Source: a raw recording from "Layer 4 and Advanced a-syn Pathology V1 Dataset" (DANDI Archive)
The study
Alpha-synuclein preformed fibrils, which seed Lewy-like aggregates, were injected into mouse primary visual cortex (V1), and neuronal calcium was imaged there in vivo months later. The collection was made to follow activity in layer 4 (Scnn1a-Cre:GCaMP8s mice, 3-6 months after injection) and at an advanced stage of pathology (Thy1-jRGECO1a mice).

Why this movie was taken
It is one visual stimulation run of many (labelled DG, read as drifting gratings) in live mouse 1780, 3 months after injection, 400 µm deep. Whether this mouse got fibrils or was a control is not stated, and stimulus times are not stored. GCaMP8s, targeted mainly to layer 4 excitatory neurons, brightens when they fire; it does not label aggregates. Left: fluorescence at fixed contrast. Right: dF/F in the same field against each pixel's 30th percentile in this clip, black 0% to white +71%; fine speckle is noise, embossed edges are tissue motion. 150 frames cover 0-59.6 s, each averaging 4 raw frames (10 Hz), so brief events are blurred. This is an excerpt (raw frames 251-850 of 1500), rigidly aligned and smoothed; bleaching is uncorrected. Scale not recorded; orientation may be changed.

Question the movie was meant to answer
Which cells, if any, change in calcium signal during the run, when, and are any changes shared across the field?

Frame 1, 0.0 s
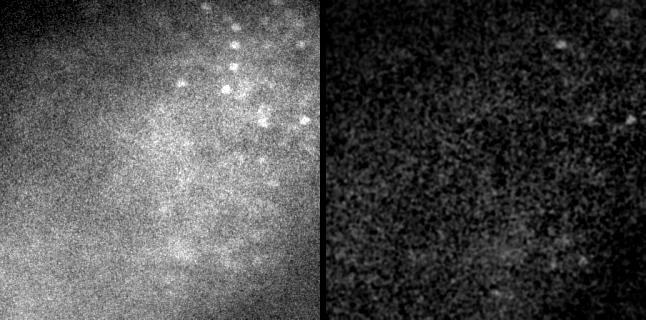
Layer 4 of mouse primary visual cortex receives strong thalamic input, and its excitatory neurons normally pass visual signals on to the upper layers. When these cells fire, calcium enters through voltage-gated channels, binds GCaMP8s and brightens it, then is pumped out. The signal therefore tracks spiking with a lag and cannot show single spikes reliably here. Gratings should drive scattered, orientation-tuned cells, while arousal or locomotion can shift many cells together. The run can show which cells respond and whether they do so jointly. It cannot show whether alpha-synuclein aggregates are present, or when a grating appeared.

At this moment the network is mostly quiet, with a few cells active. About ten compact somata stand out in one part of the field, over a diffuse haze that probably comes from labelled dendrites, axons and out-of-focus cells. Resting brightness also depends on expression and depth, so bright cells need not be firing. Only two of these somata, one in the short row of bright cells and one near the field edge, are clearly above their own baseline; a third is marginal. Weak, broad elevation in the neuropil opposite the bright somata could be low-level activity, or slow drift or bleaching.

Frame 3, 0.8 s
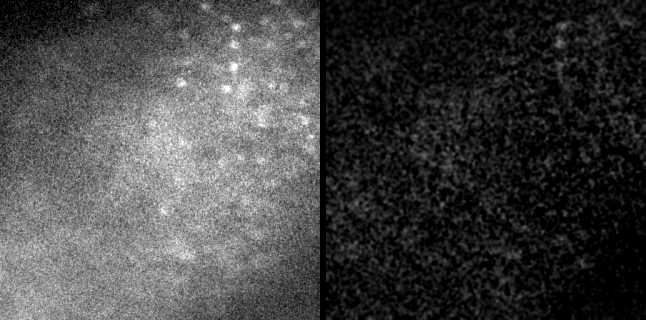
The few active layer 4 cells appear to be settling, and no joint response has begun. The edge soma falls progressively to near its own baseline within 0.8 s, a pace that fits a pause in firing while calcium is extruded or buffered and GCaMP8s releases it. The elevated soma in the row of bright cells also weakens but stays slightly raised, and its neighbour in the row now shows a faint rise, too weak to call a response.

A small shift in imaging depth is a serious alternative. Several somata in the central haze and near the edge look more distinct now, yet do not stand out above their own baselines, as expected if tissue movement brought them into focus rather than spiking brightening them. The same shift could dim the edge cell. The broad neuropil elevation has mostly faded too, faster than bleaching would normally allow, so brief low-level activity or movement now explains it better.

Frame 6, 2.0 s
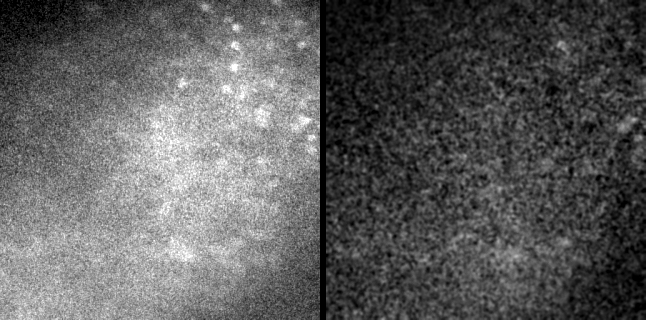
The layer 4 network may be entering a weak shared rise in activity. The haze of labelled dendrites, axons and out-of-focus cells climbs above baseline across much of the field by 1.2 s, eases slightly, then is stronger at 2.0 s, most clearly in the neuropil far from the bright row. Grating drive or a change in arousal could produce such a rise, probably by adding small calcium signals across many processes, but without stimulus times the two cannot be separated.

Individual cells do not follow one course. A small group of somata at the field edge rises from 1.2 s and is better defined by 2.0 s, making it the best candidate for new firing. In the bright row, one soma stays modestly raised while its neighbour fades.

Depth movement remains a serious rival: the soma beside the row and one in the lower haze lose definition while edge somata look larger, so focus may have changed.

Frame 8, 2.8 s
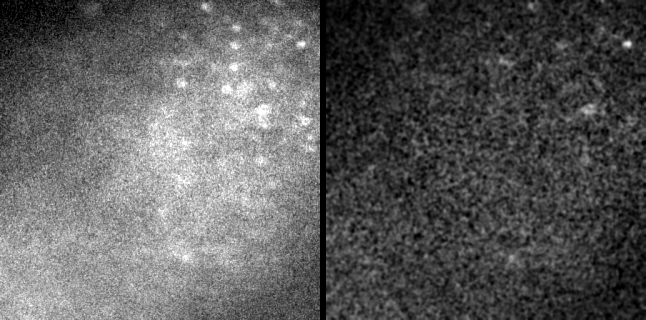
Activity in a couple of layer 4 somata now stands out above a shared rise that has not gone away. One small soma near the field edge, level with the bright row, is clearly above baseline by 2.4 s and slightly stronger at 2.8 s, while few of its neighbours rise above the haze. A compact rise that grows over two samples fits repeated spiking, with calcium entering faster than it is cleared. A larger soma, between the row and the edge, peaks near 2.4 s and is weaker and more spread by 2.8 s, so its burst is probably briefer, or it has moved.

The neuropil holds the level it reached at 2.0 s, so the shared increase lasts at least a second rather than being a flicker. Sustained input to many fine processes would do this, although a slow change in focal depth could too. The edge group that was the best candidate for new firing falls back towards the haze around it.

Several other somata sharpen with little dF/F gain of their own while the top of the row dims. Movement in depth could therefore explain the larger cell's change, but less easily the small soma's strong, isolated rise.

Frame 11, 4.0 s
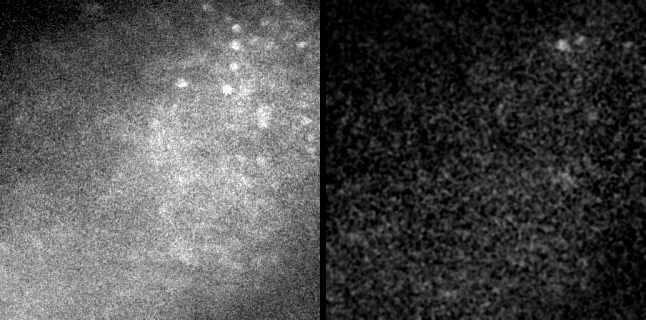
Activity overlaps between layer 4 cells rather than spreading. The small edge soma is strongest at 2.8 s and declines steadily, to about half by 4.0 s, fitting a burst that has ended, with calcium being cleared and GCaMP8s releasing it. Meanwhile the row soma that was already raised when the clip began climbs again from 3.2 s and is the strongest signal at 4.0 s, joined by a weaker spot just beside it, either a second cell or a process. Different orientation tuning or ongoing spontaneous firing could produce such a sequence; it does not show that one cell drives the other.

The shared neuropil rise, present since 1.2 s, dips at 3.2 s, reaches its highest level at 3.6 s and drops by 4.0 s. Shared input or a change in focal depth could do this. The row soma holds its signal while its surroundings darken, which favours spiking, although the cell beside it in the lower haze loses definition. The larger soma's rise has mostly gone by 3.2 s, so it was brief whatever its cause.

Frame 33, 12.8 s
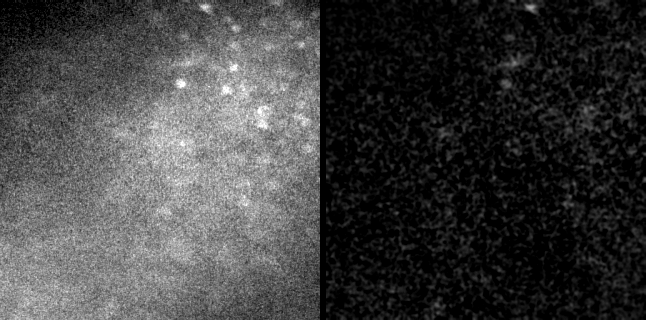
The layer 4 network is sparsely active, with different cells standing out in turn and one pair overlapping. The row soma that led at 4.0 s climbs further to a peak near 5.2 s, and the top soma of the row joins it from about 4.4 to 6.0 s. Their overlap outlasts the dip in the haze, so the two probably fire together for a second or so through shared tuning or input. Both are near baseline by 8.8 s, when almost the whole field is quiet.

A small soma above the cell beside the row flares around 6.8 s and again, more strongly, from 10.4 to 11.2 s, fading by 12.4 s. It stays bright while the surrounding neuropil falls, which fits short bursts of spiking followed by calcium clearance. A lower soma is modestly raised at 11.6 to 12.4 s and weaker at 12.8 s. The cell at the upper field edge, briefly raised near 7.2 s, becomes the strongest signal from about 12 s.

The neuropil brightens across the whole field to peaks near 7.2 and 10.8 s, continuing the rise that peaked at 3.6 s. This even spacing suggests a repeating shared input, possibly the gratings, more than chance movement; the tissue moves sideways by less than a tenth of a soma's width, though focal depth may vary.

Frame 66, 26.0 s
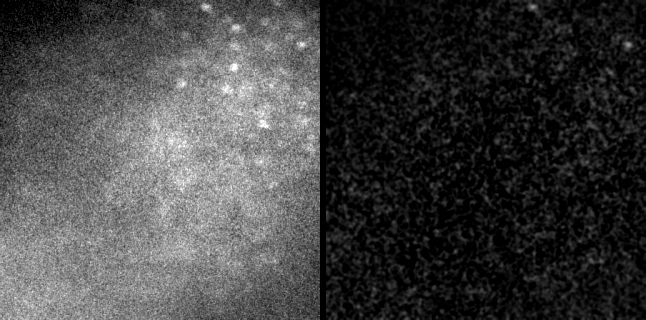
Two layer 4 somata are repeatedly active together while most of their neighbours stay quiet. The upper-edge cell remains raised for much of the time from 12 s and peaks at 19.2, 20.4, 22.8 and 24.8 s. The small side-edge soma, the same cell that fired near 2.8 s, rises with it at 18.8 to 19.2 s, more weakly near 23 s, and most strongly at 24.4 to 24.8 s, when both jump within a sample from near baseline. Each gains about half its baseline brightness over its surroundings. By 26.0 s both are weaker but still modestly raised, a rapid rise and slower fall that fit bursts followed by calcium clearance. Several joint rises make shared tuning or common input plausible; they do not show a direct connection.

A lower soma has a brief rise at 15.2 s, and the top and lowest row somata rise weakly near 21 s.

The neuropil continues to brighten across the whole field, with peaks near 14.8, 18.8 and 22.8 s, about 4 s apart, as well as some between. Such regularity favours repeated visual drive over chance movement. The pair's joint rises often ride on these brightenings but are several times larger than the surrounding haze, so the haze cannot account for them.

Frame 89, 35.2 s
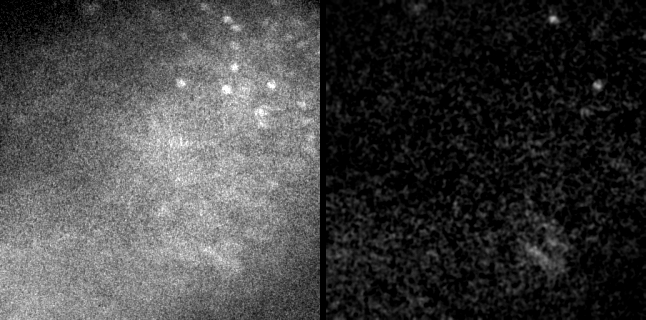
Layer 4 activity now combines single-cell responses with a local, diffuse one. A soma in the central haze flares at 27.2 s and fades over about 2 s. The soma between the bright row and the side edge rises briefly at 30.0 to 30.4 s, with the small soma above the cell beside the row. After the field falls below baseline around 32.0 s, broad brightening begins by 33.2 s, and the same between-row-and-edge soma becomes strong by 33.6 s, peaks at 34.0 to 34.4 s and is weaker at 35.2 s, fitting a burst followed by calcium clearance. Another soma beside the top of the row rises from 34.4 s and is strongest at 34.8 s, so the cells respond in overlapping sequence.

In the lower neuropil, a patch much wider than one soma emerges by 34.4 s, peaks at 34.8 s and persists, weaker, as the field darkens. Its oblique streak at 35.2 s is also visible in the fluorescence and the tissue is not displaced then, so it probably reflects an active dendrite or axon, or an out-of-focus cell.

The deep dip and rebound interrupt the roughly 4 s recurrence of field-wide brightening, which is clear again at 34.8 s. Shared input is likely, but a change in focal depth is not excluded. The upper-edge and side-edge pair does not repeat its joint response.

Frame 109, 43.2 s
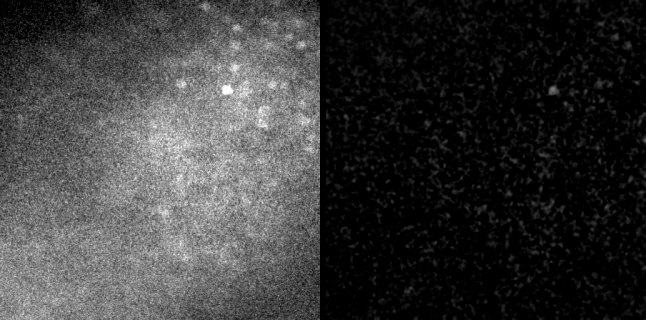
A repeated partnership precedes a new single-cell response. The lower neuropil patch fades to near baseline by 37 s, then returns at 38.4 to 39.2 s with a compact, soma-sized focus. The soma between the row and the side edge comes back with it, about 4 s after the two were first active together. Shared tuning or input could explain the repeat. The focus stays raised after the surrounding field goes dark at 39.6 s and is nearly gone by 41.2 s, which favours local spiking in a cell near the focal plane or a bright dendrite. The cell beside the row is modestly raised near 38 s and again near 41 s.

Activity then moves to the lowest soma of the bright row. It stands out by 42.4 s and is strongest at 42.8 s. At 43.2 s it is weaker but still raised, although the neuropil has gone dark, which favours a burst of spiking in this cell. The between-row-and-edge soma rises a third time with it, and the upper of the paired bodies rises more weakly.

The whole field peaks near 34.8, 38.8 and 42.4 s and falls sharply after each. This roughly 4 s repetition, with almost no sideways displacement, favours a recurring shared input over irregular movement.

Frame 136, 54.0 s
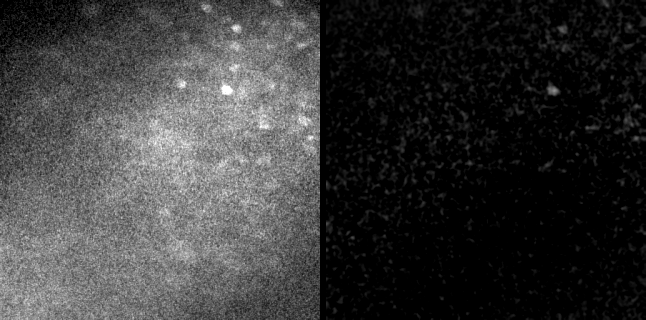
The lowest soma of the bright row becomes a recurring responder, and the cell beside the row joins it once. A soma in the lower haze first flares alone at 43.6 s against a dark field and fades within a second. The lowest row soma then rises at 45.6 s and stays raised until about 47.6 s, joined by the side-edge soma near 46.8 s.

The cell beside the row begins to rise at 49.6 s and is already strong at 50.0 s, when the row soma is only modestly raised. Both are strongest at 50.4 s, although the neuropil is fading. Sharp, cell-confined signals against a falling background favour spiking in partly overlapping bursts, through shared tuning or input. By 51.2 s the first cell is near baseline and the second only weakly raised, as calcium is cleared. The row soma rises again from 53.2 s and stands out at 54.0 s.

The field is brightest near 45.6, 50.0 and 53.2 s, with deep troughs between. The row soma's episodes begin close to these brightenings and outlast them, so recurring input probably drives both, with longer firing in this cell. Thin streaks at the edge cells at 54.0 s fit a brief tissue movement, so changes there are uncertain.

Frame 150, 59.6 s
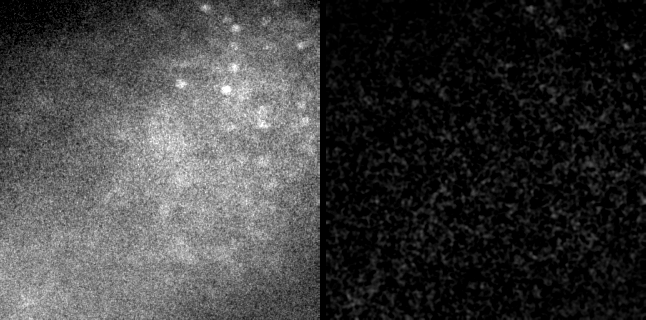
Layer 4 repeats two partnerships, then returns almost to baseline. The lowest row soma climbs from 54.4 s, and is strongest from 54.8 to 55.6 s, when the cell beside the row is only starting to rise. By 56.0 s the latter is brighter, although the neuropil has gone dark, so a field-wide change cannot easily explain the pair. The row soma now leads, whereas the cell beside it led at 50.0 s, which suggests overlapping tuning or shared input rather than one cell consistently driving the other. Both decline over the next second, as expected when firing slows and calcium is cleared, and the row soma stays weakly raised.

The side-edge soma, active earlier near 2.8 and 24.8 s, rises at 54.8 to 55.2 s and again from 57.2 s. It stays strong until about 59.2 s, and the upper-edge cell rises with it at 58.8 to 59.2 s, a weaker return of their earlier partnership. Both have fallen by 59.6 s.

The field brightens near 55.2 and 58.8 s and falls each time, continuing the roughly 4 s recurrence.

Across the clip, firing is probably sparse and staggered, with a few recurring cells and pairs. The repeating shared rise suggests grating drive, but orientation tuning and any effect of alpha-synuclein remain untestable here.

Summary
Layer 4 excitatory neurons receive thalamic input and pass visual signals on, largely to the upper layers. Their spiking admits calcium, which brightens GCaMP8s until the calcium is cleared. Here firing was probably sparse and staggered: most somata stayed near baseline while a few stood out in turn. Two upper row somata overlapped at 4.4-6.0 s. One small side-edge soma was active near 2.8, 19, 24.8, 46.8, 55 and 57-59 s, joined by the upper-edge cell at 19, 24.8 and 59 s.

The lowest soma of the bright row changed most. It was almost silent for 41 s, apart from a weak rise near 21 s. It then brightened repeatedly, near 42, 45-47, 50 and 53-56 s, and stayed weakly raised almost to the end. The cell beside the row joined it around 50 and 56 s.

The haze of processes and out-of-focus cells rose and fell across the whole field by roughly 10-20%, most often every 4 s.

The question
The movie answers much of it. Which cells changed, and when, is clear for a few: the side-edge soma and upper-edge cell (24.4-24.8 s), the soma between the row and the edge (34 and 38-39 s), and the lowest row soma (42.4-43.2, 50.4 and 54.8-56.0 s). The row soma is the most convincing, because its signal is confined to the cell, recurs, and persists while its surroundings are dark.

Changes are shared at two scales. Small groups of cells overlap repeatedly, and the whole field follows a rhythm of 4.0 s. The rhythm scales with local brightness, unlike stray screen light, which would add the same amount everywhere. Sideways displacement is under a tenth of a soma's width and does not follow it. The same period dominates two other grating runs, and in all five grating runs examined it peaks at a similar phase of the recording clock (weakly in two), whereas the one spontaneous run lacks it. Repeating grating presentations are therefore the likeliest cause. In layer 2/3, neuropil responses to gratings are more reliable than those of neighbouring somata [PMC5519560]. Stimulus-locked movement in depth is not excluded, bleaching complicates slow trends, and orientation tuning cannot be tested without stimulus times.

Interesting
1. The field-wide 4 s rhythm suggests that most grating presentations reached this layer 4 tissue, although few somata followed each one. I am fairly confident of the rhythm and moderately confident of its cause. Aligning it to the stimulus log, with a calcium-insensitive red marker to exclude movement, would test it.

2. The lowest row soma switches from near silence to repeated bursting after about 41 s. It was already distinct at 0 s, so focus alone is an unlikely cause. Its episodes begin at about 4 s intervals, near the shared rises, and outlast them. Perhaps recurring visual drive met raised excitability or a state change; a preferred grating alone would need to be shown several times in a row. I am fairly sure of the change, not of its cause. Stimulus, pupil and running records would separate these.

3. Pairs recur: the upper-edge and side-edge cells, the soma between the row and the edge with the lower patch, and the lowest row soma with the cell beside the row. In the last pair the order of rise reverses between 50 and 56 s, against one cell always driving the other. Shared tuning or input is plausible; confidence is moderate for the first two and low for the last. Trial-by-trial correlations across runs, at the full 10 Hz, would show whether the pairings are reliable.

